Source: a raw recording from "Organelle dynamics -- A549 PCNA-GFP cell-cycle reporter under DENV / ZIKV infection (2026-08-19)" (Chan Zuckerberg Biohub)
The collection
Live A549 human lung adenocarcinoma cells with PCNA endogenously tagged with GFP, a cell-cycle reporter of S-phase replication foci, were left uninfected (well B2) or infected with dengue (B3) or Zika virus (B4), both at MOI 5. There are 25 fields per condition, one well each; 70,000 cells were seeded per well. Fields of one well can overlap, so they are not independent replicates.

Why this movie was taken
It is one dengue field from a systematic collection made to record organelle and cell-cycle marker dynamics during infection; it was not chosen for what it shows and may be uneventful. Left panel: PCNA-GFP fluorescence (white), the archive's projection, which may not span the cells' whole depth, at gamma 0.55 and fixed contrast; the brightest parts can saturate. Right panel: label-free phase of the same field, one plane. No channel reports which cells are infected. 67 frames, 30 min apart, 5 to 38 h after infection, so virus was added before filming. 0.227 µm per pixel. No correction for bleaching, drift or focus.

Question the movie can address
How do PCNA signal level, pattern and location, and cell number, shape and division, behave over time in a dengue-treated well, and does anything change?

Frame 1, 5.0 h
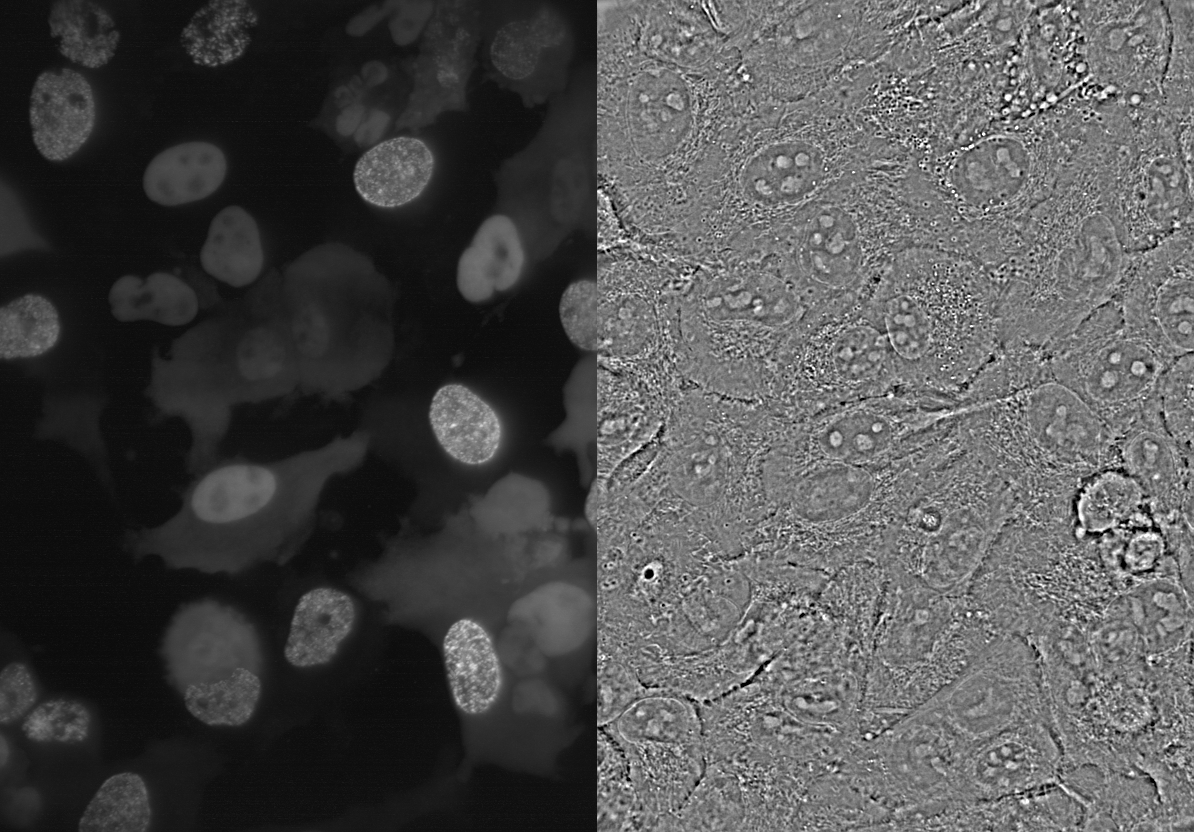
The system is a near-confluent sheet of A549 lung carcinoma cells carrying GFP on their own PCNA, the ring-shaped clamp that holds DNA polymerases on the template. In G1 and G2, PCNA is mostly dissolved in the nucleoplasm and leaves nucleoli dark; in S phase it loads at replication sites and forms foci, typically fine and numerous early, then fewer and coarser. At mitosis it spreads through the cell. Dengue replicates its RNA on ER-derived membranes in the cytoplasm, so the movie asks whether cell-cycle progress, PCNA location or survival shifts as infection could advance.

At 5 h the cells are cycling out of step. Many nuclei are replicating DNA, with dense fine foci in several and coarser clusters in a few near the field edges, while others hold smooth PCNA and are in G1 or G2, which this marker alone cannot separate. Some flat interphase cells also show PCNA-GFP through the cytoplasm, including two neighbours whose nuclei barely exceed it; leaky nuclear envelopes, altered import or freed GFP could explain this. A refractile, rounded cluster is probably dying cells. With infection unmarked and so early, none of this can be assigned to dengue, and it serves as the baseline.

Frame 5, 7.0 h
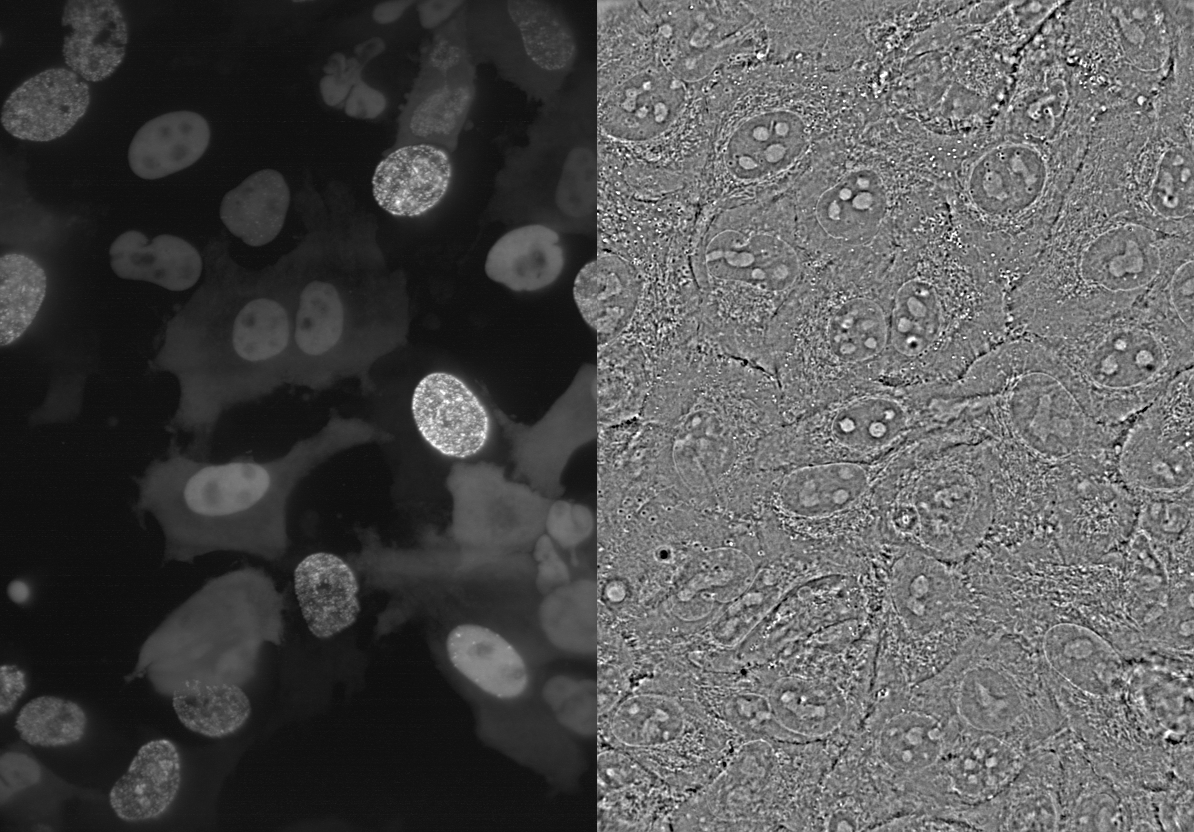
One cell finishes replicating its DNA in this interval. The nucleus in the lower part of the field gathers its PCNA into fewer, coarser clusters by 6.0-6.5 h, as expected of late-replicating heterochromatin, then by 7.0 h is nearly smooth with a few residual spots. The clamps have mostly unloaded, so this cell is probably entering G2. Other nuclei keep dense foci and are still in S phase.

The two neighbours with cytoplasmic PCNA steadily concentrate it in their nuclei, and their nucleoli become clear dark gaps. That matched, gradual recovery fits sister cells rebuilding nuclear import after a division before filming, so early G1 now explains them better than leaky envelopes or freed GFP; the division itself was not seen.

The refractile cluster I called dying has flattened, leaving spread cytoplasm and lobed, fragment-like nuclear bodies beside it, so death is less certain; faulty mitotic exit is possible. None of this points specifically to dengue.

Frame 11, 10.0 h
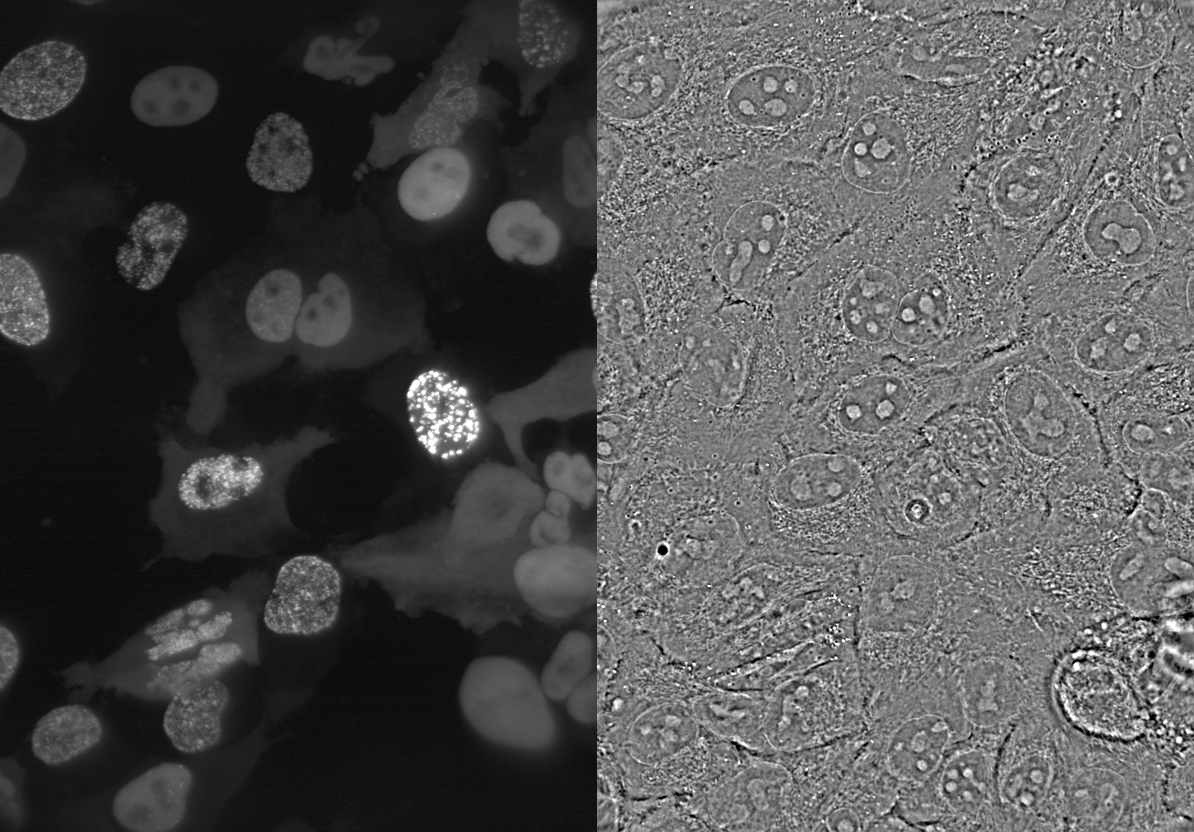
The cells keep moving through S phase, and one now reaches mitosis. The lower cell I placed in G2 at 7.0 h holds smooth nuclear PCNA until 9.5 h; by 10.0 h PCNA fills its whole rounded, refractile body, so its nuclear envelope has probably broken down. That supports the G2 call and puts G2 near 3 h.

Other nuclei finish or start replication. The upper-right one coarsens its foci by 8.5 h and has nearly cleared them at 9.0 h, probably entering G2; the brightest nucleus shifts from fine, rim-lined foci to the large clusters of late S. Smooth nuclei load PCNA at about 7.5, 8.5 and 9.5 h, marking G1-to-S entry. In one cell with cytoplasmic PCNA, several elongated nuclear pieces gain foci together from 7.5-8.0 h, suggesting one lobed or fragmented nucleus under shared S-phase control.

A flat cell without detectable PCNA-GFP rounds at 8.5 h and by 9.0-10.0 h lies flat again as two adjacent parts, each with its own nucleus, so it probably divided. Many nuclei lack signal, so the reporter samples only some cells. No dengue-linked arrest is evident.

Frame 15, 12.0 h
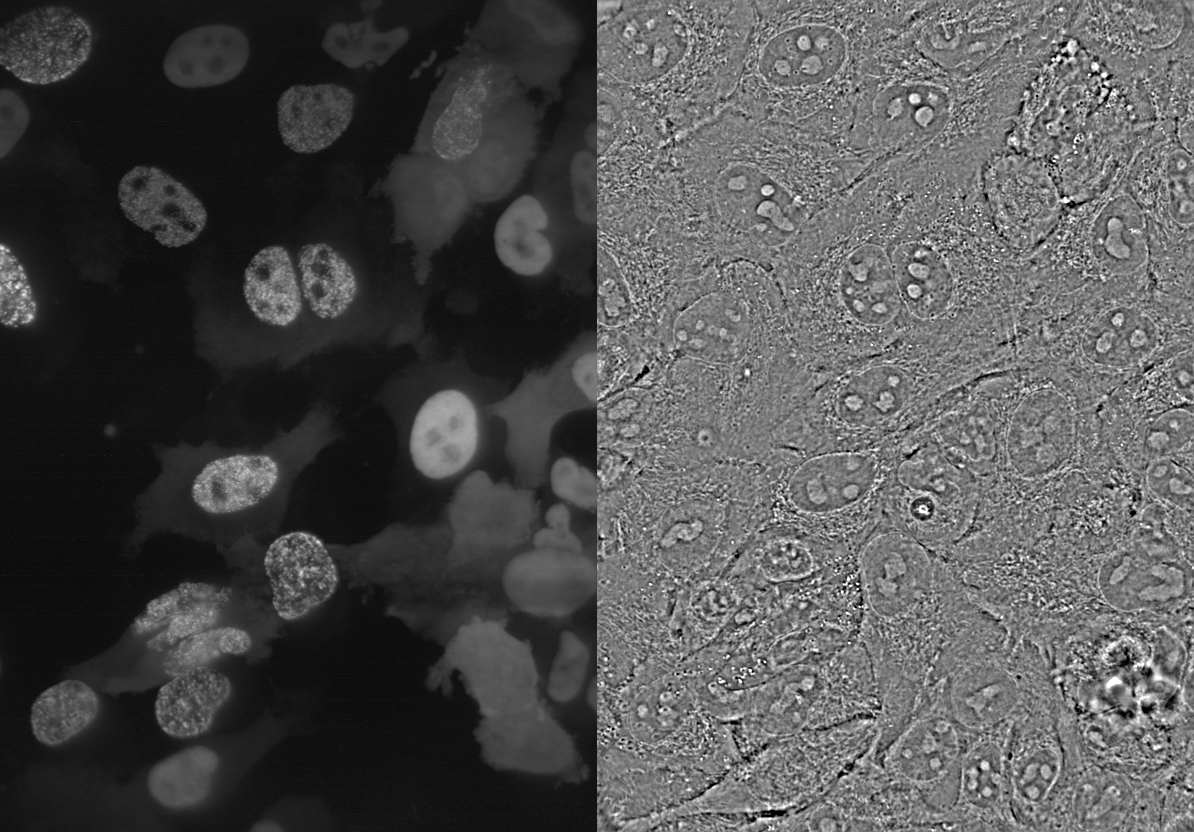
Three cells complete mitosis while others start or finish S phase, so this population is still cycling at 12 h. In the smooth, bright upper nucleus, PCNA escapes into the rounding cell at 10.5 h as the envelope probably opens; two daughters separate by 11.5 h and are spreading by 12.0 h. If this is the nucleus that cleared its foci at 9.0 h, its G2 was only about 1.5 h, so the earlier 3 h is not a general value. The lower mitotic cell also splits by about 11.0 h. Both daughter pairs still hold PCNA throughout the cell, which supports slow post-mitotic reimport. A cell without detectable PCNA-GFP also divides, leaving two small nuclei.

The paired nuclei load PCNA about 1 h apart, at 10.0-10.5 and 11.5 h. This asynchrony favours separate sisters over one binucleate cell. The brightest nucleus loses nearly all its large late-S clusters within 30 min and is smooth by 12.0 h, marking probable G2 entry. No dengue-linked block is evident.

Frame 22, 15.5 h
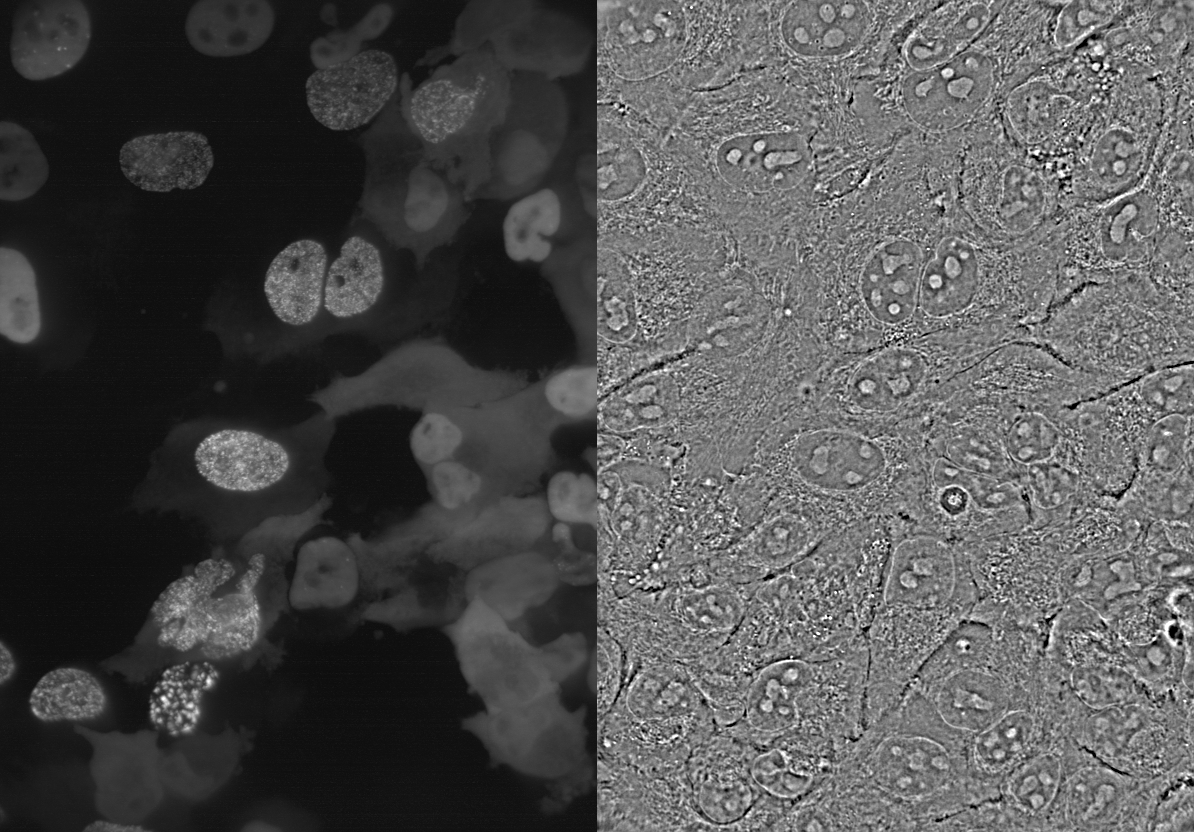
Cells keep crossing from S phase through G2 into division. The bright, smooth nucleus releases PCNA through a rounded cell by 12.5 h, with a central band consistent with a metaphase plate, and two daughters separate by 13.0 h. If this is the nucleus that left late S after 10.0 h, its G2 lasted under about 2.5 h. The daughters then recover unequally. Two small nuclei in or beside the lower one refill with PCNA by 14.0-15.0 h, whereas the upper one flattens with PCNA still through its cytoplasm and a nucleus slightly dimmer than it, so post-mitotic import is slow or failing there. A lower cell rounds and divides on the same schedule, and a cell without detectable PCNA-GFP probably divides near 14.0 h.

The central-lower nucleus gathers PCNA into large clusters by 14.0 h, retains a few spots at 14.5 h and is nearly smooth by 15.5 h, so late replication ends abruptly. The upper-left nucleus clears similarly after 15.0 h, while the lowest one enters late S.

The lobed nucleus still carries foci about 7.5 h after gaining them, despite its changing shape, so replication persists there. No dengue-linked arrest is evident.

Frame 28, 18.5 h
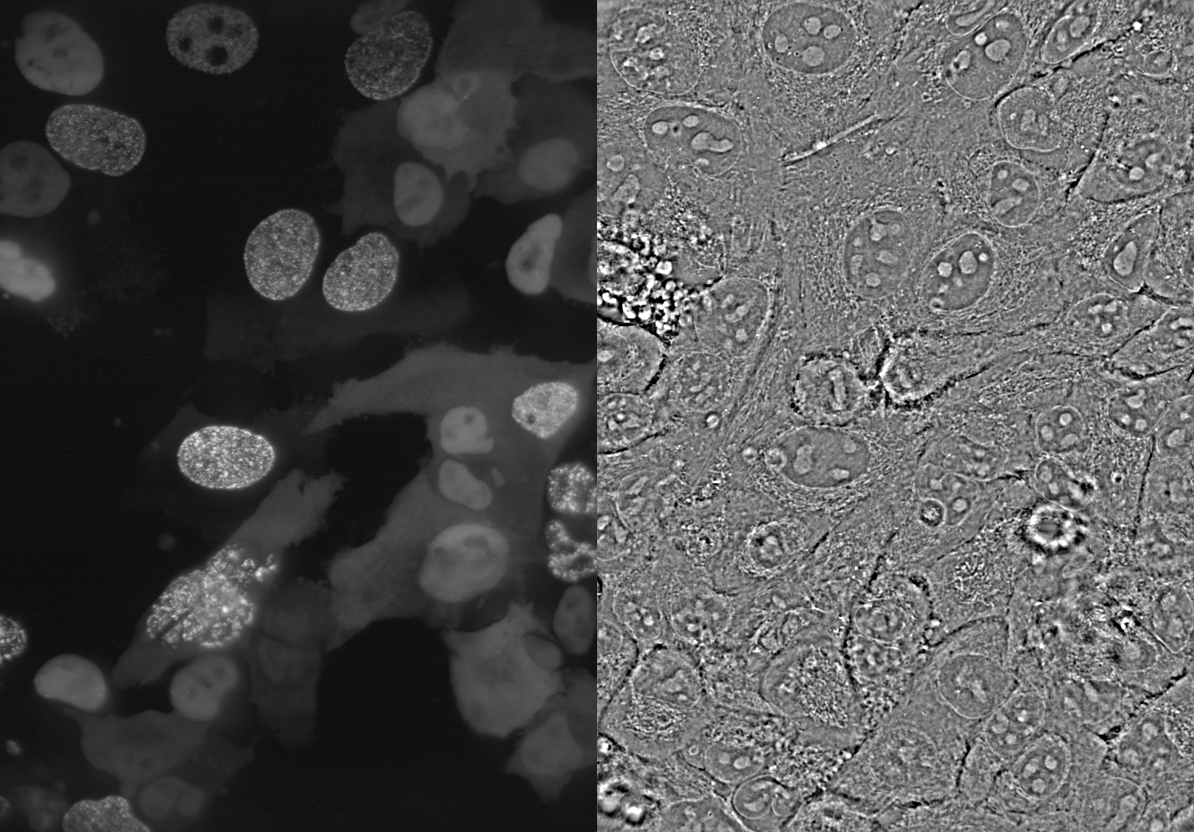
The population keeps turning over through S phase, G2 and division. Late replication ends in sequence: the lowest clustered nucleus is smooth by 16.0-16.5 h, its left neighbour coarsens at about 17 h and clears by 18.5 h, and an upper-right nucleus loses its coarse foci between 18.0 and 18.5 h. All three pass through large clusters first, as expected of a completed S phase, so these cells are probably entering G2. Meanwhile nuclei near the right edge load PCNA at about 16.0-17.0 h, and a top nucleus gains foci at 16.0-16.5 h, marking new S entry.

The smooth central-lower nucleus releases PCNA into a rounded cell at 17.0 h, which appears to divide by 18.0 h; several cells without detectable PCNA-GFP also divide.

The lobed nucleus coarsens its foci, including those in a small satellite piece, about 10 h after loading. Uninfected cells of this collection take about 8-16 h over S phase, so this progress toward late S is ordinary. The paired nuclei move apart, further favouring separate cells.

At 18.5 h a left-edge nucleus has shrunk and brightened inside a cell covered in refractile vesicles, probably the first apoptosis-like death. Dengue-specific arrest remains unsupported.

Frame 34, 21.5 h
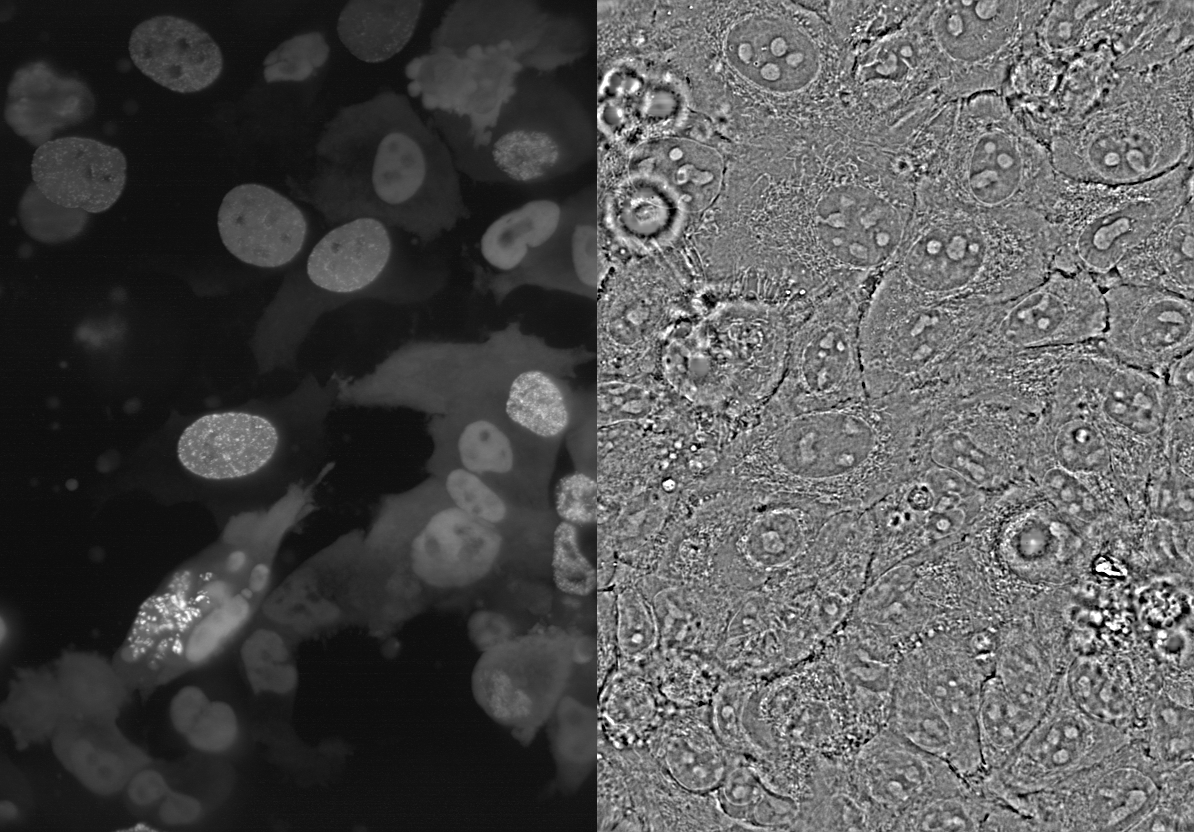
Two changes begin together: cells die, and replicating nuclei release their clamps early. The shrunken left-edge nucleus has broken into PCNA-bearing globules by 19.0 h, and the refractile body largely fades by 21.5 h. Two upper-left cells follow, one lost among blebs at 19.5 h and one fragmenting at 20.0 h. This looks like apoptosis; no marker ties these cells to dengue.

Between 19.0 and 21.5 h, five nuclei lose most of their foci, usually within 30 min: the pair at 19.0 and 20.5 h, an upper-left nucleus at 19.5 h, a top one at 20.5 h and the bright central one at 21.5 h. None passes through the large late-S clusters seen in earlier exits, several keep sparse spots, and they had replicated for about 9-13 h. This resembles interrupted rather than completed S phase, perhaps stalled forks; in other human cells ATAD5 removes PCNA from stalled forks [PMC6914801].

Other cells still cycle. Two right-hand nuclei gain foci around 19.0-20.0 h, and two PCNA-positive cells round at 20.5 h and divide by 21.0 h. Part of the apparently single lobed nucleus clears its coarse clusters at 20.0 h while the rest keeps them, so it probably comprises two overlapping nuclei.

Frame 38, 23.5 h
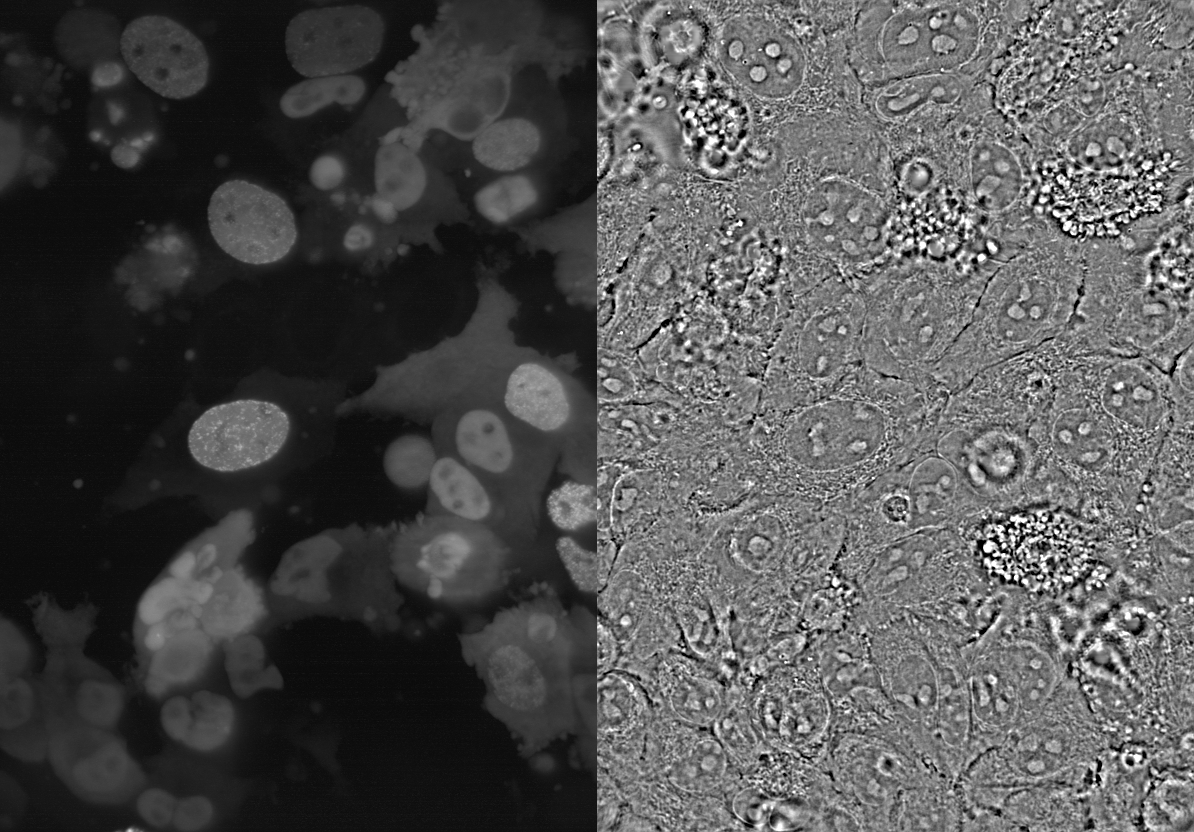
Cell death accelerates sharply, with at least five cells collapsing within 2 h, most of them at separate sites. The right-hand member of the upper central pair keeps only residual PCNA spots at 21.5 h. Its nucleus buckles at 22.0 h and is reduced to PCNA-bearing globules by 22.5 h while its surface blebs vigorously. An upper-left nucleus with similar spots, two smooth right-hand nuclei and the large smooth central-right one follow by 23.5 h. This looks like apoptosis and is not confined to S phase.

Replication keeps failing in others: the bright right-hand nucleus, in S phase only since 16.0 h, loses its fine foci at 22.0 h without late clusters, and the top nucleus that loaded then fades to faint spots.

Not every cell is blocked. The lobed nucleus drops its coarse clusters cleanly by 22.5-23.0 h, ending an S phase of about 14-15 h, within the uninfected range. Its smooth neighbour rounds at 22.5 h with a plate-like band and is two cells by 23.0 h, a PCNA-positive division that shows they were separate. In the upper-right cells that divided by 21.0 h, PCNA stays in blebbing cytoplasm around darker nuclei, so import after mitosis is failing there.

